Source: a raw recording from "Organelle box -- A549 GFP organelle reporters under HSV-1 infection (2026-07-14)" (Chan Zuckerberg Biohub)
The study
Live A549 human lung adenocarcinoma cells, each well carrying one GFP-tagged organelle marker, are left uninfected or infected with mCherry-tagged herpes simplex virus 1 (HSV-1) at MOI 3 and imaged on a spinning-disk confocal every 3 h.

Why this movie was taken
It is one of 32 infected fields (wells C3, D3) with this marker; 18 uninfected fields (A3, B3) are controls. Nobody chose it for what it shows. Top left: GFP-tagged ATG101, listed as marking autophagosome formation sites; the name is doubtful, since the pattern matches EDC4 (P-bodies) on other plates and two lines may have been swapped. Top right: label-free phase, one plane. Bottom left: viral mCherry, which fills infected cells, one plane. Bottom right: Hoechst (DNA), one plane. Seven frames, at 0, 3, 6, 9, 12, 15 and 18 h after virus was added; 0.351 µm per pixel. GFP is a maximum projection that may not span the cells' depth. Fluorescence is shown with fixed contrast and gamma 0.7; the brightest parts can saturate. Bleaching, drift and focus are uncorrected. Cells can move, divide or detach unseen between frames.

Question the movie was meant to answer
Do the GFP marker, cell shape, viral mCherry and nuclear DNA stain change over 18 h after virus is added, and if so when and in which cells?

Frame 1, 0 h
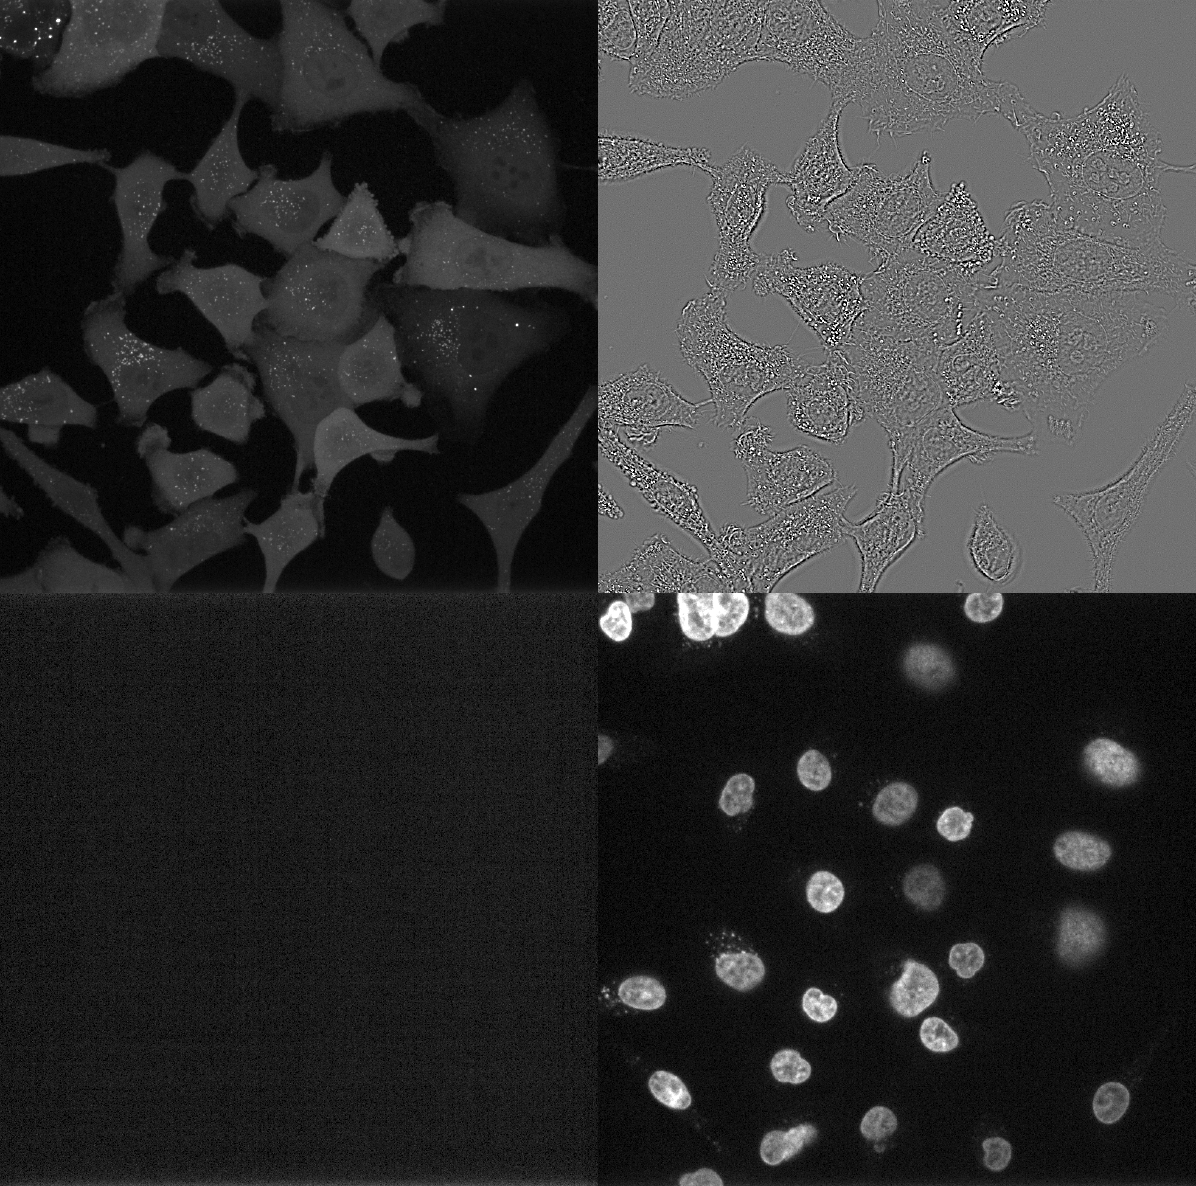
These are A549 lung carcinoma cells at the moment HSV-1 is added, still running their own gene expression. Normally the nucleus makes mRNA and the cytoplasm translates, stores or degrades it. If the tagged protein is really EDC4, a decapping scaffold, its puncta are P-bodies, condensates of untranslated mRNA and decay factors; if it is ATG101, they would be autophagosome initiation sites. Many discrete puncta over a diffuse cytoplasmic pool, present without starvation, fit P-bodies better but do not settle it. Their number varies widely, from dense perinuclear clusters to almost none, so each cell needs its own baseline.

HSV-1 is known to deliver its DNA to the nucleus, express genes in a cascade, build replication compartments that displace host chromatin, and degrade host mRNA through the vhs nuclease. The experiment asks whether the puncta, cell shape and chromatin change as viral mCherry appears.

No cell shows mCherry above background, as expected before viral expression, though this cannot show which cells virus has reached. Cells are mostly spread and attached, with protrusions and neighbour contacts, and the nuclei are mostly oval with textured chromatin. A few are lobed or indented, a variation that precedes infection and should not later be credited to virus.

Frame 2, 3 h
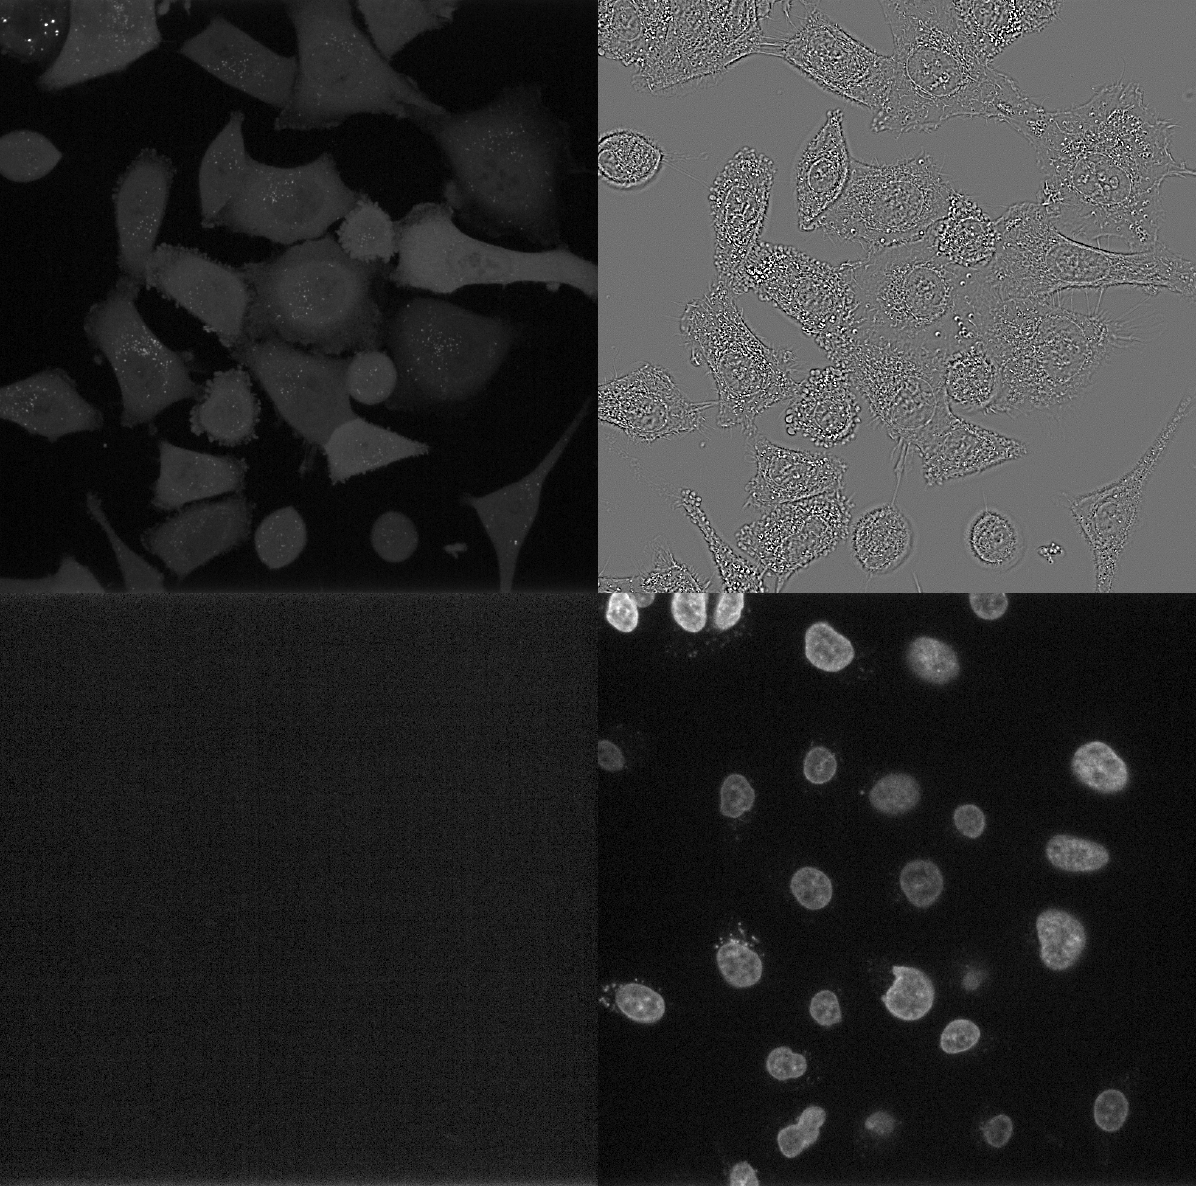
Several cells have let go of the substrate and contracted before any mCherry is detectable. The elongated cell at the left edge and the tailed cell at the lower centre have drawn in their processes and become lemon-shaped, and others have rounded up or grown blebbed margins, while the large flat cells stay spread. Cells in two uninfected fields cover more of the substrate over the same 3 h, so retraction is probably an early effect of virus (HSV-1 is known to disturb actin and adhesion) rather than of handling alone. Without mCherry no single cell can yet be called infected. Reporter expression and maturation probably still lag behind viral entry.

GFP puncta are fewer and fainter in many cells, yet persist in several, including the left cell with a perinuclear cluster. Incoming vhs need not be the cause: uninfected fields lose puncta over the same interval at least as strongly. Recovery from handling, bleaching or focus could lower the count everywhere.

Chromatin remains textured with no obvious replication-compartment voids. Hoechst is dimmer in many smaller nuclei, but focus has shifted: flat cells' nuclei have sharpened while some rounded cells' nuclei have blurred.

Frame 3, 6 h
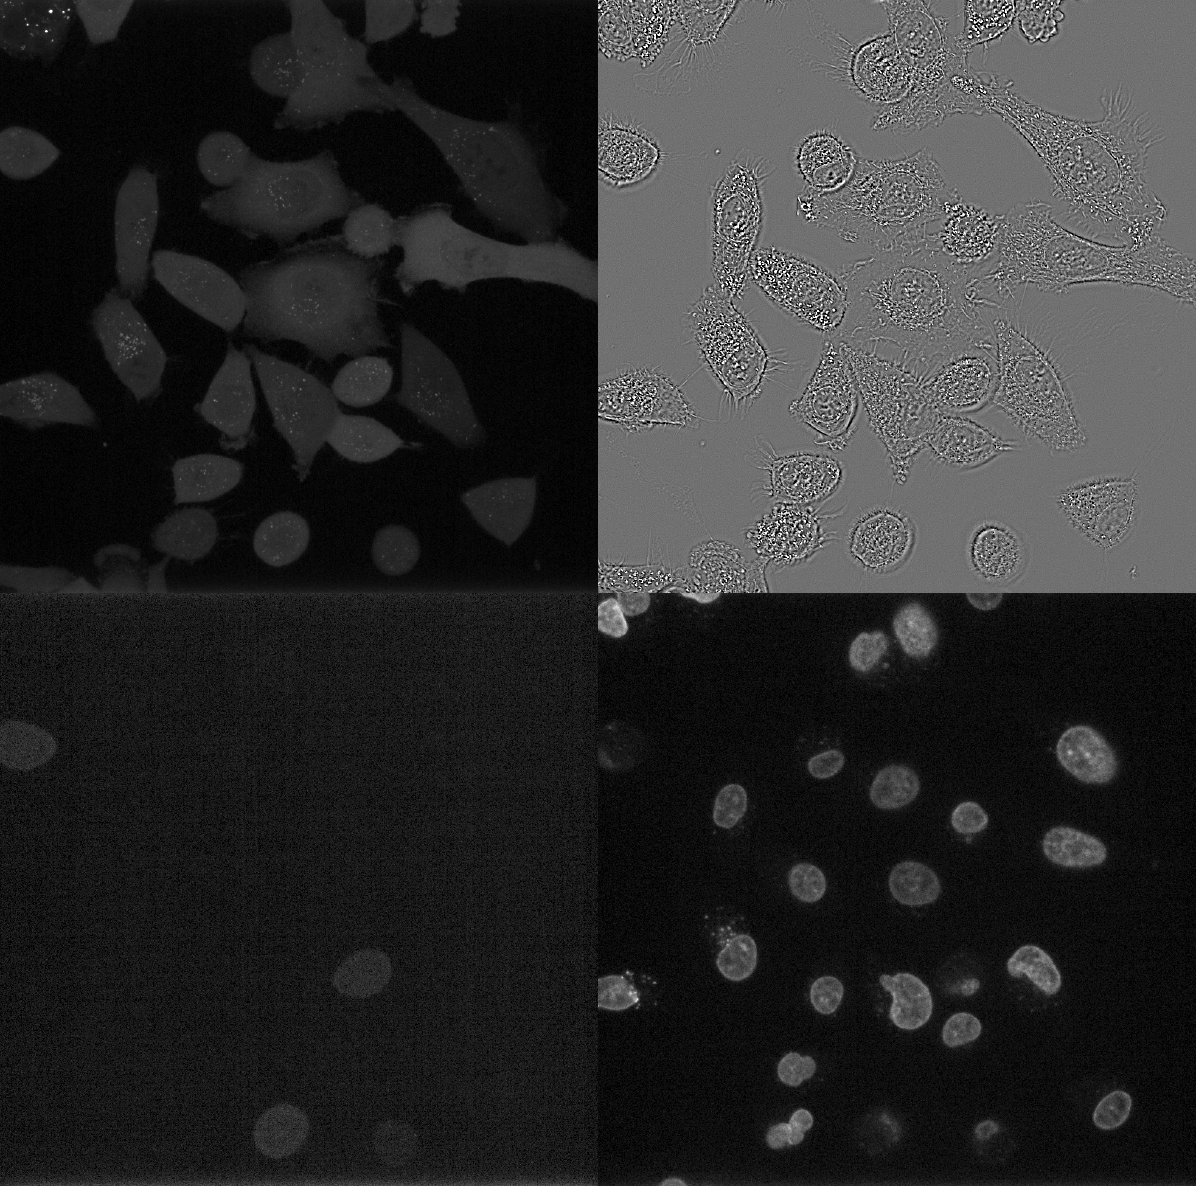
Viral gene expression has now reached detectable levels in four cells, where mCherry fills the cell body: the left-edge and lower-centre cells that were lemon-shaped at 3 h, and two small rounded ones, the lower one barely above background. All four had contracted before the reporter appeared, so their early retraction was probably viral, with mCherry lagging behind it.

Most remaining cells lack mCherry, yet many are now shrinking too. Cells at the left and centre have become smooth spindles, the lower-right cell has lost its long process, and the flat right-hand cell has narrowed as its nucleus bent into a kidney shape. Retraction fibres mark where adhesions held. Cells in two uninfected fields keep spreading over these hours, so infection still below detection is likelier than general stress.

Hoechst is dim and patchy in the mCherry-positive cells. Chromatin displacement could do this, but rounding also lifts nuclei out of the plane. GFP puncta persist in many cells, including a few in the lower-centre positive cell, so reporter onset has not abolished them.

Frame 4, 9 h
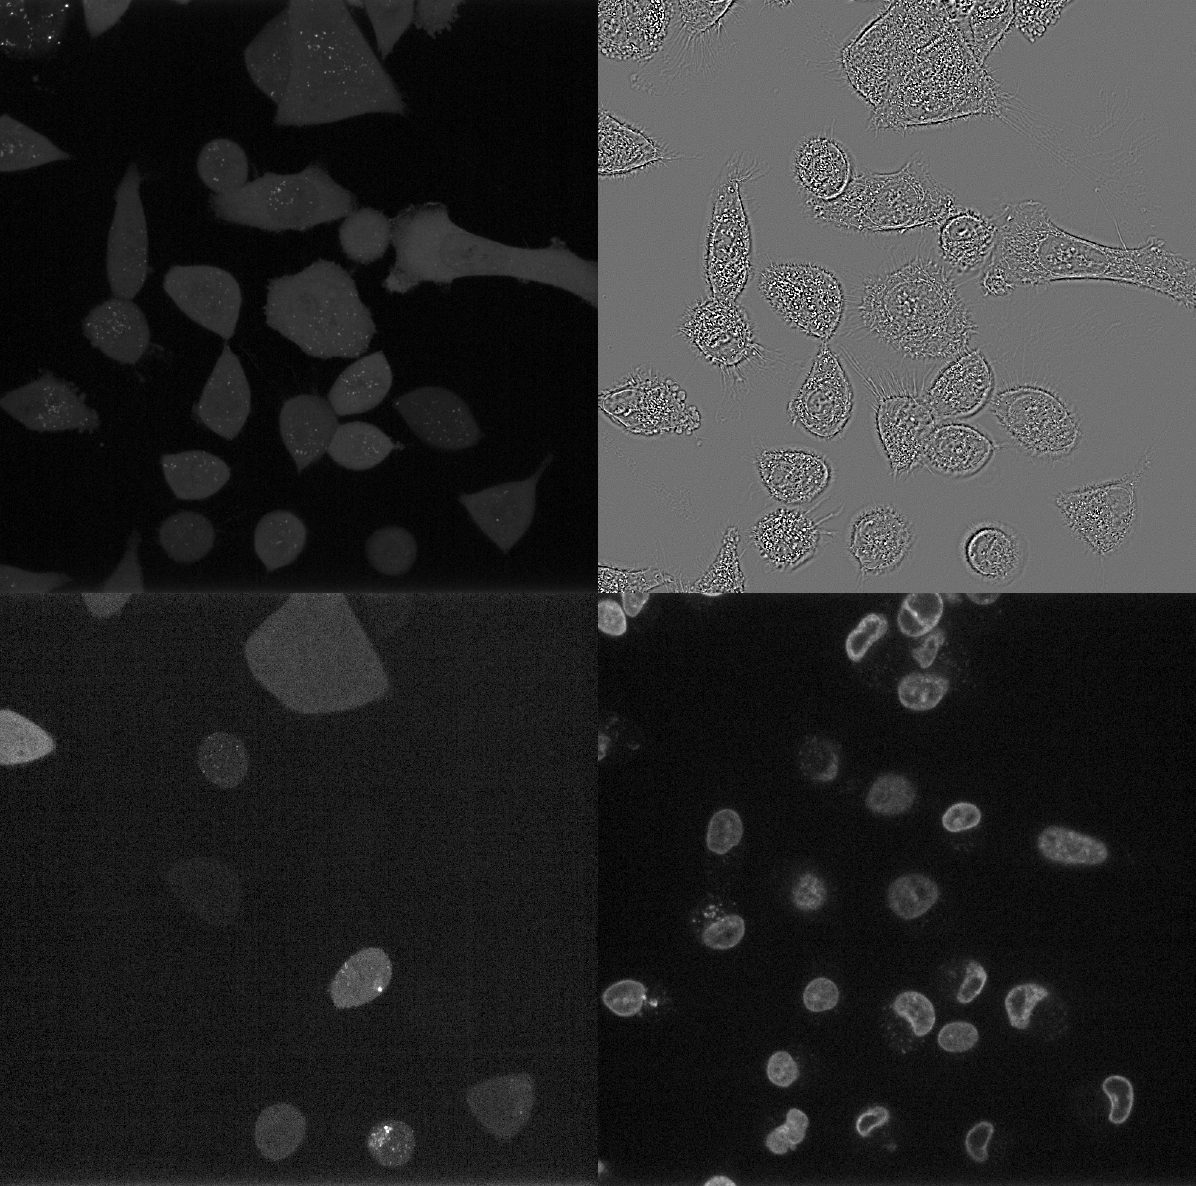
HSV-1 has probably entered genome replication in several cells, with replication compartments pressing host chromatin against the nuclear envelope, as known in other cells by this stage (PMC6832731). Hoechst now outlines a bright rim around a dark interior in three mCherry-positive cells along the bottom and in the positive cell of the central cluster, and a deep band crosses one nucleus at the top. The 6 h dimness in positive cells was therefore probably at least partly focus. The contracted flat cell at right has a similarly hollow nucleus with mCherry barely above background, so a strong reporter signal can lag behind nuclear remodelling.

mCherry has brightened in the early positives and spread to about seven more cells. The large upper-right cell has gone from its place, leaving retraction fibres that lead to a broad mCherry-positive body holding about four nuclei. A step in diffuse GFP sets off a cell on one side of that body, but the rest holds several nuclear profiles without a visible border. Retraction followed by virus-induced fusion could explain that part, but so could overlapping cells.

GFP puncta remain numerous in that body and are scattered through the right-hand cell, so infection has not dissolved them. The stretched right-edge cell stays spread, mCherry-negative and normally textured.

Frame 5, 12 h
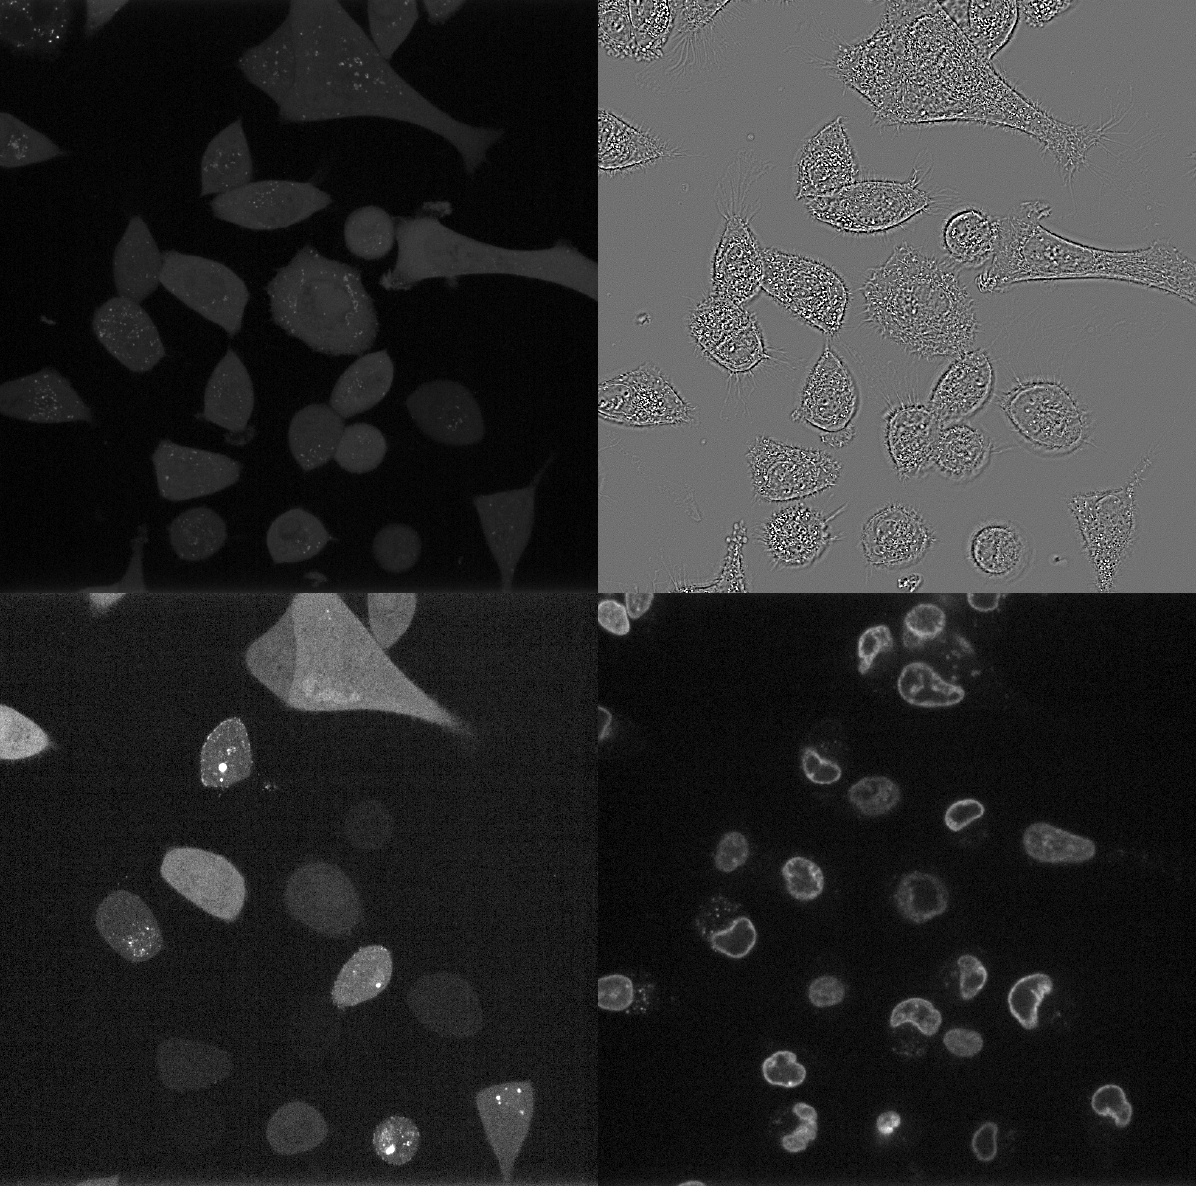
HSV-1 gene expression has spread through most of the field, and nuclear remodelling is advancing with it. mCherry has brightened sharply in the cell left of centre and is newly detectable in about half a dozen cells, including the large central cell. The contracted right-hand cell, hollow-nucleated at 9 h when its mCherry was barely above background, is now clearly but dimly positive, supporting reporter lag. Chromatin rims have appeared or sharpened in many nuclei, probably as replication compartments grow. One lower positive cell's hollow nucleus has become a small bright clump, possibly terminal condensation.

A sharp mCherry step now divides the broad upper body, along the border of the cell that diffuse GFP already set apart at 9 h. The larger part holds more than one nuclear profile in evenly mixed mCherry, so fusion or overlap there remains open. It has extended a long process, so infection has not abolished spreading. Bright mCherry spots in several cells may be aggregates or viral assemblies; in the spotted cell at left and the lower-right cell many lie over the hollow nucleus.

GFP puncta persist in positive cells, gathered into a small group in the right-hand one and a curved chain beside the central cell's nucleus, while a mCherry-negative cell in the lower-centre cluster has lost most of its bright ones. Puncta loss does not track the reporter. The stretched right-edge cell remains unchanged.

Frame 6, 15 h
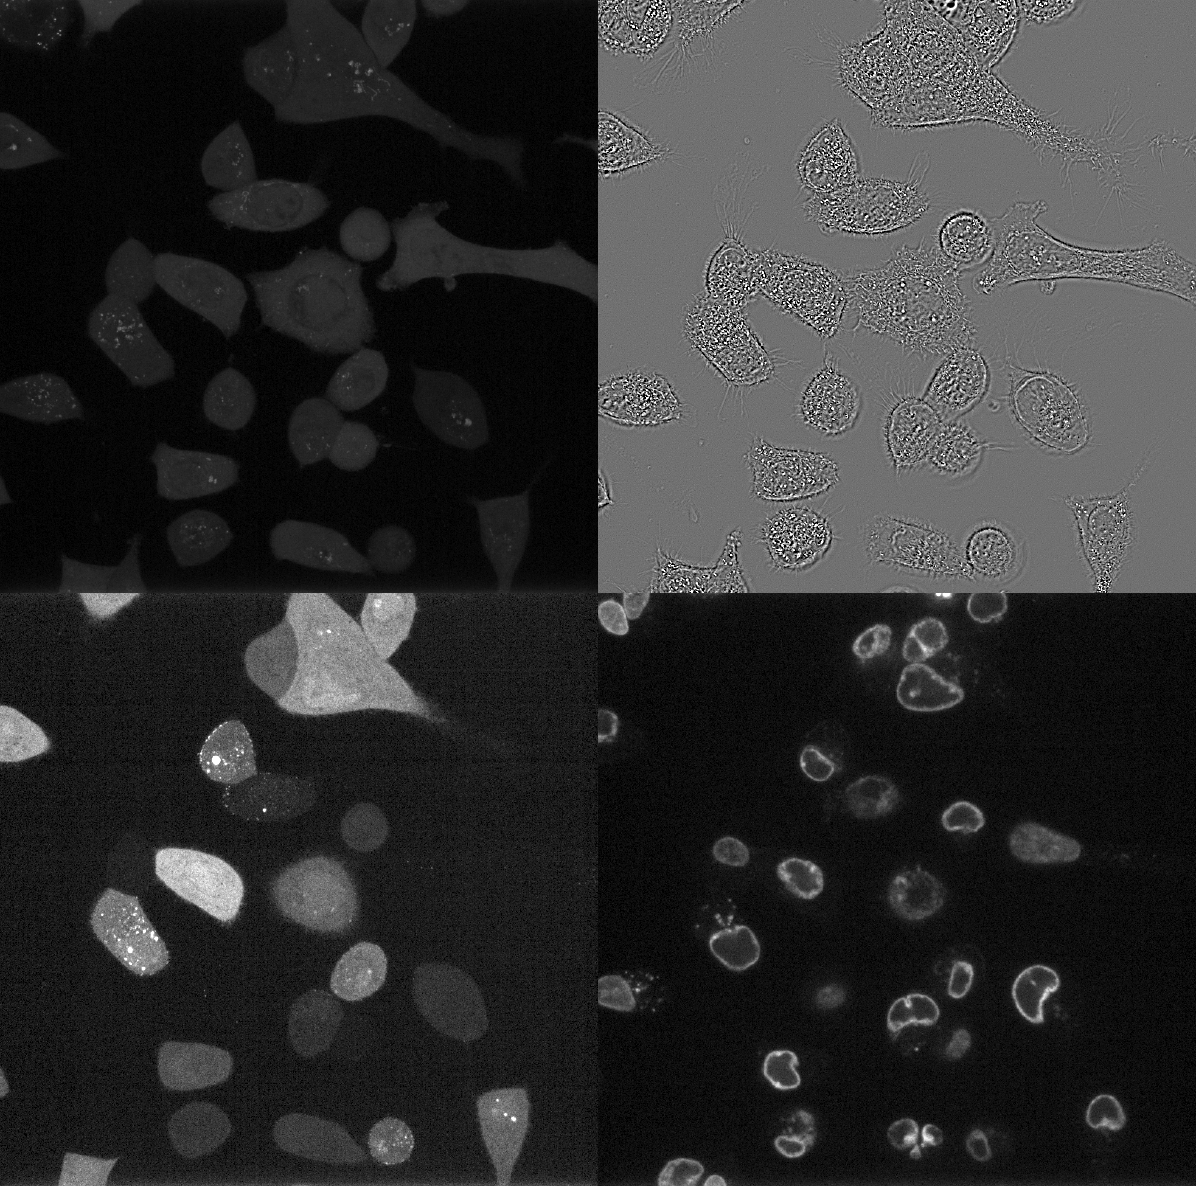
HSV-1 infection is deepening in cells already expressing viral genes, and nuclear remodelling continues in living, motile cells. mCherry has risen clearly in the cell left of centre, its spotted neighbour and the central cell, and has become faintly detectable in several others. Host chromatin is now a thinner rim around rounder nuclei, largely cleared of host DNA, in the spotted neighbour and the broad upper body, probably as replication compartments expand and merge. In the spotted neighbour and central cell mCherry is about 1.5 times brighter over the nucleus than in the surrounding cytoplasm, so viral reporter has accumulated where chromatin has cleared.

The lower cell whose nucleus had clumped has spread and elongated, and its nucleus now shows several rimmed lobes with dense masses inside. Complete collapse had not occurred, but its mCherry has barely risen since 9 h, so its viral expression may have stalled. The upper body's mCherry step persists, again arguing against fusion across that border.

GFP puncta remain, and look fewer but larger in the right-hand cell and more clustered in the upper body, where short strings have also appeared. Coalescence is possible, and strings may be elongated structures or puncta moving between focal planes; 3 h sampling cannot decide. The stretched right-edge cell still lacks mCherry and a hollow nucleus, so infection remains unsynchronised or has spared it.

